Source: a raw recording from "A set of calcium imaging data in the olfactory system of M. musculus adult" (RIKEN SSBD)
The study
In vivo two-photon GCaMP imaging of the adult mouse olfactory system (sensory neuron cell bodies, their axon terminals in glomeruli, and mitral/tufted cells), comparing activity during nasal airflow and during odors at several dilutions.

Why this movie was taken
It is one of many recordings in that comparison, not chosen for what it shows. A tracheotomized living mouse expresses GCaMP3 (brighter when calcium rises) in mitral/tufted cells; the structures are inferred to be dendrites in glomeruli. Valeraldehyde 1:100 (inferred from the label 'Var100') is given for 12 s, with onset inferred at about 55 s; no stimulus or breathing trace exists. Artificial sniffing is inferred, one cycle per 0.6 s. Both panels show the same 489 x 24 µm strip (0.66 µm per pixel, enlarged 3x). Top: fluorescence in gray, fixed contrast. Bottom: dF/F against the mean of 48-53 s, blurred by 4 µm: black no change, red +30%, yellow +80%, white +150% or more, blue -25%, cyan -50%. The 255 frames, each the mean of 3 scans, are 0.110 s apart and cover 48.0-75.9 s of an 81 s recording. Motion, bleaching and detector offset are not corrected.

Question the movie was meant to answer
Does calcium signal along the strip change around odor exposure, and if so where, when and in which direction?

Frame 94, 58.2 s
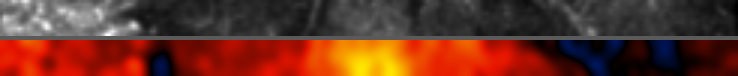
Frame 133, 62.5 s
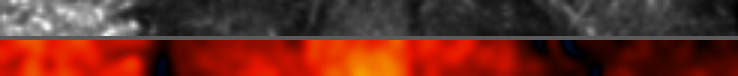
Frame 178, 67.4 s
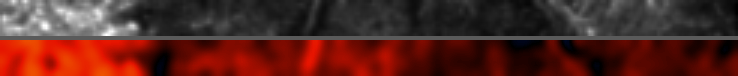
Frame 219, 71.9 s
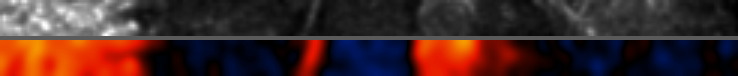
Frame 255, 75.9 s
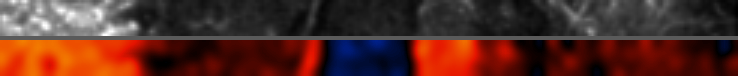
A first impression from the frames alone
Drive nearly stops across the responding regions, then rebuilds within a few sniffs in only two of them. Seen: the tufts fall to about 6%, swing up to 32%, drop to about 8% at 67.9 s, and are strongly raised again at 68.7–69.4 s. The lead domain briefly goes slightly below baseline at 67.9 s, then its rounded part climbs sniff by sniff. Inference: this looks like an offset response with a pause, rather than slow decay of the odor response. Near-baseline signal followed by a large rise in under 1 s also argues against gradual focus drift or slow residual calcium as the sole cause. Candidates are rebound after inhibition, receptor-neuron recovery, a change in airflow when the odor valve closes, or odor leaving the nose so that competing inhibition ends. The swings continue through the pause, so a complete stop in sniffing is unlikely.

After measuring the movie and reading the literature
One-sniff gap, then activity returns after odor
When a 12-second odor puff is judged to end, one patch of a mouse's smell center goes quiet for one sniff and then becomes strongly active again, while a neighboring patch stays below its starting level; this happened in all four trials opened, all from one field in one animal, and the cause is untested.

No clean-air trial, dilution series, sensory-axon recording or stimulus trace could be examined, so what follows establishes a sequence, not its cause. It comes from four repeat trials of one field in one animal.

When the inferred 12 s valeraldehyde exposure ends, neighboring mitral/tufted domains behave differently, in steps of one artificial sniff (0.6 s). In the round domain, calcium release per sniff is about 1.0 on the last odor sniff, below baseline on the next, 0.54-0.74 on the second and about 1.0 on the third, in 4 of 4 trials and 24 of 24 sub-regions. The order survives changes in assumed decay time and in sniff-window placement. Sniffing had not stopped: the far-right region keeps its normal sniff swing in the gap.

The first reader's account is wrong for the bright tufts. Their near-baseline values are troughs of the sniff wave. They keep 56-88% of their odor drive in the gap sniff, fall to the pre-odor range in only 2 of 64 sub-regions, then rise above their late-odor drive. 'Only two' regions is also too narrow, since the area right of the round domain shows a weaker version. The central domain, among the strongest to odor, never returns (0 of 32 sub-regions) and stays 21-30% below baseline.

Several measurements cut against a clean offset response. Far-right swings and mean also grow after odor, which leaves room for an airflow change. The tufts do not pause, which fits a lingering trace of odor. A small shift and slight loss of structural match coincide with the event, mainly at the right end in the main movie. Peak timing moved in all regions and did not separate the sources. The ON and OFF images match (r=0.98), but shared anatomy accounts for part of it.

Frame averaging, smoothing, saturation or repeated frames cannot create the sequence, and calcium decay cannot bring a signal back. I put real post-odor activity at about 90%, an offset response proper at about 60%, and residual odor at about 20%.

Offset responses in mouse bulb are known. PMC13066794 reports them in mitral/tufted glomerular dendrites, largely as populations opposite to the ON pattern; PMC3578271 in juxtaglomerular cells. What remains as new is the sniff-resolved ON-gap-OFF sequence in one domain. The likely source paper was not readable and may show it.

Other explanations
(a) Residual falling odor acting on sensitive, adapted or antagonized glomeruli: fits the tufts, which keep firing at +1, and the >=8 s duration; must also explain the complete gap in the round domain. Needs dilution series. About 20%, not excluded.

(b) Valve or airflow change: far R rise is 0.37-0.43 at +2, against 0.26-0.36 before, and its mean rises by about 0.1, which favors some change. Against it as main cause: mid L returns to its baseline swing (0.32 before, 0.32-0.36 after) and the central domain is suppressed. Needs a clean-air blank. About 8%.

(c) Out-of-focus ON structure overlaid on a different OFF structure: matching patterns argue against it, axial blur not testable. About 10%; it leaves the OFF activity real but removes the same-dendrite claim.

(d) Focus or lateral shift: a sustained shift of about 1 um or less and a small transient loss of structure correlation exist, but cannot give a rise in one domain beside a fall in the next, with renewed sniff swings of 0.46-0.77. About 2%; slow drift may add to the tuft elevation.

(e) Calcium decay or GCaMP kinetics alone: central domain decays with tau 0.44-0.51 s and does not return. Under 1%.

(f) Averaging or projection: each frame is 3 scans (0.11 s), about 5.5 frames per sniff, so averaging cannot create or hide a 0.6 s gap. Smoothing of 4 um could mix neighbors at edges, not across the 30 um domain. The excerpt starts at 48 s and ends at 75.9 s, so the duration of the return is unknown. Baseline choice and detector offset scale dF/F and could change amplitudes, not the order. Sniff-window choice was tested.

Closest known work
PMC13066794 (opened in part) is nearest. Same: two-photon GCaMP of mitral/tufted glomerular dendrites in mouse, OFF responses, suppression of ON glomeruli after odor, persistence for seconds. Differs: awake mice, GCaMP6f, 5 s odors, trial averages; ON and OFF ensembles described as nearly mutually exclusive and anticorrelated. Left as new: a sniff-resolved ON, one-sniff gap, OFF sequence in one domain under regular artificial sniffing; I saw none in the passages read.

PMC3578271 (opened in part): juxtaglomerular neurons with OFF calcium responses, tied to offset by varying odor duration. Differs: cell bodies, no sniff-resolved gap in the passages read.

PMC7378796 (opened in part): sniff-locked signals in sensory and mitral/tufted neurons; background only.

Patterson et al. 2013 PNAS (not opened; cited in PMC13066794): odor afterimage in the bulb.

PMC4585128, PMC8474650 (not opened; hits): adaptation to odor, relevant to the receptor-recovery rival.

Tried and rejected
Whole-strip pause: rejected; tufts keep 56-88% of odor drive at +1 and only 2 of 64 sub-ROIs fall to the pre-odor range. First deconvolution with a free tau failed in trial 10 (tau 6.2 s, wrong starting peak); redone with the correct peak and fixed tau. Peak-phase test of air-driven versus odor-driven activity: not decisive, because phase also shifts in far R (0.68, 0.47, 0.55 cycles before, during, after). Extra control movie: not available.

